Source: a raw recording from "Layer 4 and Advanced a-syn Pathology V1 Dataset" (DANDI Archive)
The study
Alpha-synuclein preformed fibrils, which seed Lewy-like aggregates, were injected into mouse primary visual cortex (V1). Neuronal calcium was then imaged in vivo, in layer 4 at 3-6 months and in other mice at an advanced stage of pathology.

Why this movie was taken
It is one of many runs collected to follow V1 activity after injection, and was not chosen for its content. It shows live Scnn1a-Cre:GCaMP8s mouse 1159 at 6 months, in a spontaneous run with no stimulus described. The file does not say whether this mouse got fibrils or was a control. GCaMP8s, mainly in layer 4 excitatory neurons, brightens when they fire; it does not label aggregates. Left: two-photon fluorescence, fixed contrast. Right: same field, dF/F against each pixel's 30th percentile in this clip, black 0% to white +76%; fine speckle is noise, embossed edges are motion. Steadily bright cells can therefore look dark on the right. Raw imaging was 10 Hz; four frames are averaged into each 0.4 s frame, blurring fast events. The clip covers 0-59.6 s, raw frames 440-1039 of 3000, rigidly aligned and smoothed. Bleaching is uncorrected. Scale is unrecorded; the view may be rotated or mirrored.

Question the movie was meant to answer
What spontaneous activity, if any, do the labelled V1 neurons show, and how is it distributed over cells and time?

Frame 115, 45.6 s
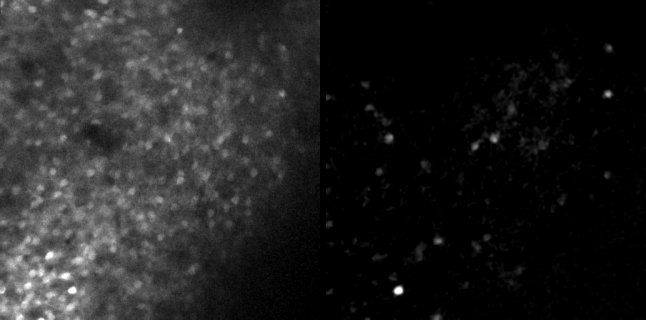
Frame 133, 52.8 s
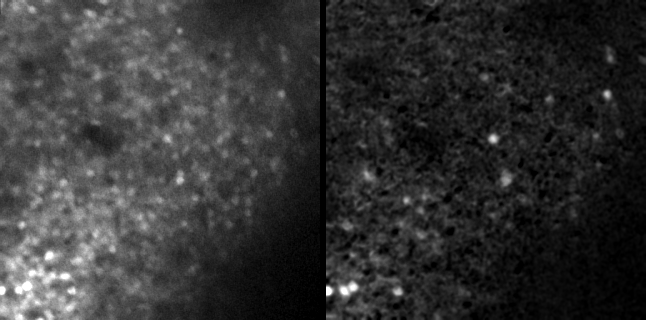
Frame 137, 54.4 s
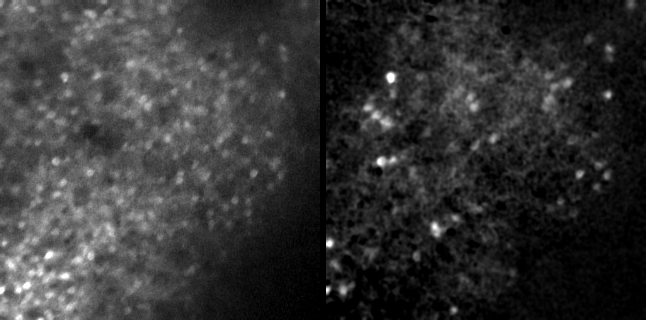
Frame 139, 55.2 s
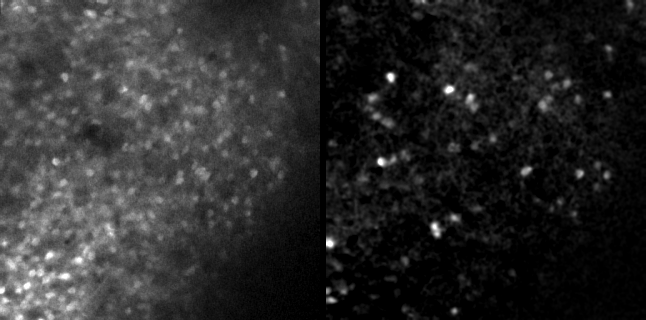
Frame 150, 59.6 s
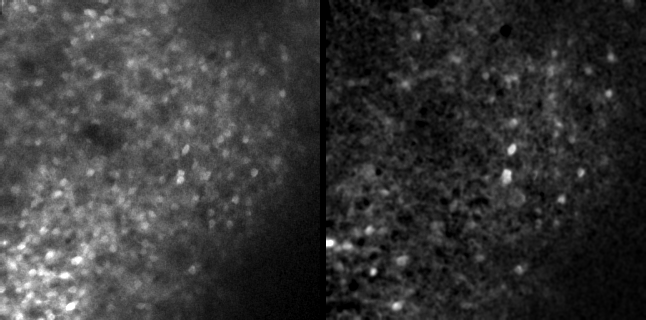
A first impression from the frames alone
Earlier active neurons become dark pits beside newly lit neurons, so the 54 s peak mixes a changed plane with real transients. Seen: at 54.4 s a dark pit sits about where the gap-side neuron active at 35-45 s had been, and a bright pair appears next to it. Another pit lies about where the lower dense-margin neuron of 22-28 s had been, beside another newly bright touching pair. The margin pit is already visible at 52.4 s, and the gap-side pit is still there at 59.6 s, yet the newly bright cells fade by 57.6 s. Inference: a persistent axial shift hid some cells and exposed others, which inflates dF/F because the baseline came from the old plane. A static shift alone would leave the exposed cells bright, so their fading argues that at least some were real calcium transients, perhaps linked to arousal. This allows part of the clip's largest population event to be separated from artefact.

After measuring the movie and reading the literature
Dark pits are mostly quieted neurons, not hidden ones
In this one clip, the dark spots near 54 s lie on nine neurons that had all fluctuated strongly earlier, and most had begun to fade seconds before, so a baseline raised by their own earlier activity explains most of the darkness; a small movement of the imaging plane probably adds to it and cannot be excluded.

The decisive test, matching these frames to a z-stack with behaviour records, cannot be run here. What is seen is firm; its cause is inferred.

The first reader saw real pits. The gap-side and lower-margin cells lie about 13-18% below their own 30th percentiles near 54 s, among nine such pits, while the same search over frames 1-135 found one. Bright pairs do lie 11-12 px away. Over all nine, the median distance to lit cells is no better than chance, though three or four lie unusually near by cut-offs chosen afterwards.

The pit cells' history points to activity. Measured only on frames 1-112, nine of nine were among the more variable cells, and none of the 119 flattest cells made a new low at 54 s. A change of plane should not spare flat cells. Seven of nine began to fall before 52 s, six of them at 44.8-48 s. The margin cell later recovered. With a 5th percentile baseline none of the nine is deeper than 5% below zero at 54 s, so the 30th percentile over this 60 s excerpt creates most of the darkness. Whole-field brightness decides when it shows.

The newly lit cells, 14 of 238, rise from frame 135, peak near 139 and keep a median 13% of the rise. The first reader's inference that at least some are real transients is supported. Four-frame averaging blurs their onsets and smears any movement at frame 136, so which came first cannot be read.

Several measurements go the other way. All nine pits are 4-18% below their own earlier minimum at frames 137-140, and 11 cells make new lows then, against 0-6 in reference windows; three remain at the end. Texture shifts slightly and lastingly near frames 113 and 136. One cell, at the top, drops 22% across the smear and keeps fading. A small, partly brief movement probably adds to the effect. A large one is unlikely: mixing in 20-30% of a displaced image dims 22-63 cells, against 8-9 seen, although that control is only a lateral stand-in.

Late pits occur in four of five other movies, mostly in variable cells, and are absent from the one low-activity run. One of those movies is itself unstable. Rigid alignment and single-plane projection of a moving brain could therefore produce part of the pattern. No claim about fibrils can be made, since treatment is unknown.

The nearest opened paper, on baseline choice (PMC8032960), already covers the principle, and z-motion in V1 is described in PMC7318612. The record does not mention the event. What remains is a caution for reading dF/F pits.

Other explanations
1. Persistent axial shift as the main cause (about 10%). For: registered local patch correlation is 0.994-0.995 within quiet stretches but 0.982 across about frame 113, 0.984 from 124-133 to 146-150, and 0.972 from 100-111 to 146-150, with more uneven local shifts; (30,179) drops at the smear. Against: no flat cell makes a new low (0 of 119); cells losing >12% from frame 128 to 147 are 7 of 238, within the control gaps (5-11); dark-gap depth is unchanged. Activity itself also lowers patch correlation. In a synthetic control, mixing in 20% of a laterally displaced image dims 22 cells and 30% dims 63, against 8-9 seen; it is a stand-in for a z-stack and does not exclude a shift below about 20%.
2. Small or brief plane or non-rigid shift adding to real activity (about 50% that one exists; not exclusive). It would explain the transient extra lows at 137-140 and the drop in (30,179).
3. Brightened surround: lit cells raise the local background that I divide by, deepening nearby pits. It fits the near-neighbour excess (p=0.008-0.025) and recovery by 146-150. Likely minor; not tested alone.
4. True suppression of active cells as others fire (about 20%, not exclusive). At frame 135, 9 cells fall as 13 rise (0 of 500 circular shifts reached this), but falls alone are not synchronous beyond chance (p=0.20), and motion could cause both.
5. Noise: under 5%. Bleaching: under 3%; pits are local and several recover.

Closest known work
Nearest: PMC8032960 (passages opened) compares F0 methods and shows that the choice changes inferred events, with some negative amplitudes, which it says could come from unaccounted bleaching. Same: baseline choice makes sub-zero values. Differs: here earlier activity with a 30th-percentile baseline. What is left as new: only this worked example.
PMC7318612 (passages opened): z-motion in awake mouse V1 changes the brightness of small structures and can alter apparent running correlations; it states that somata of about 10 um change relatively little with a few microns. Same: the artefact the first reader proposed. Differs: boutons, with a reference volume.
PMC5030095 (passages opened): locomotion responses in layer 4 of V1. Same: state-linked layer 4 activity. Differs: behaviour recorded; the passages read describe no exchange of cells.
PMC8643497 (passages opened): fibril-seeded mice, layer 2/3 somatosensory cortex, raised spontaneous and whisking activity. Differs: area, layer, question, known groups.

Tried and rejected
Active-frame fraction as proof: partly circular, replaced by a check. Whole-frame correlation blocks as proof of a plane step: blocks also change near frames 33 and 113 and with activity. Pit-lit proximity: median test negative, near-cut-off tests positive but post hoc. A synchronous silencing event: max falls p=0.20. The decay-time fit uses only 4 lit cells. A relative sharpness threshold did not flag frame 136. A first registration script failed and was rewritten. Automatic cell detection in a check found only 1-3 pit cells per late window in this movie, fewer than the pixel search of a check (4-9).

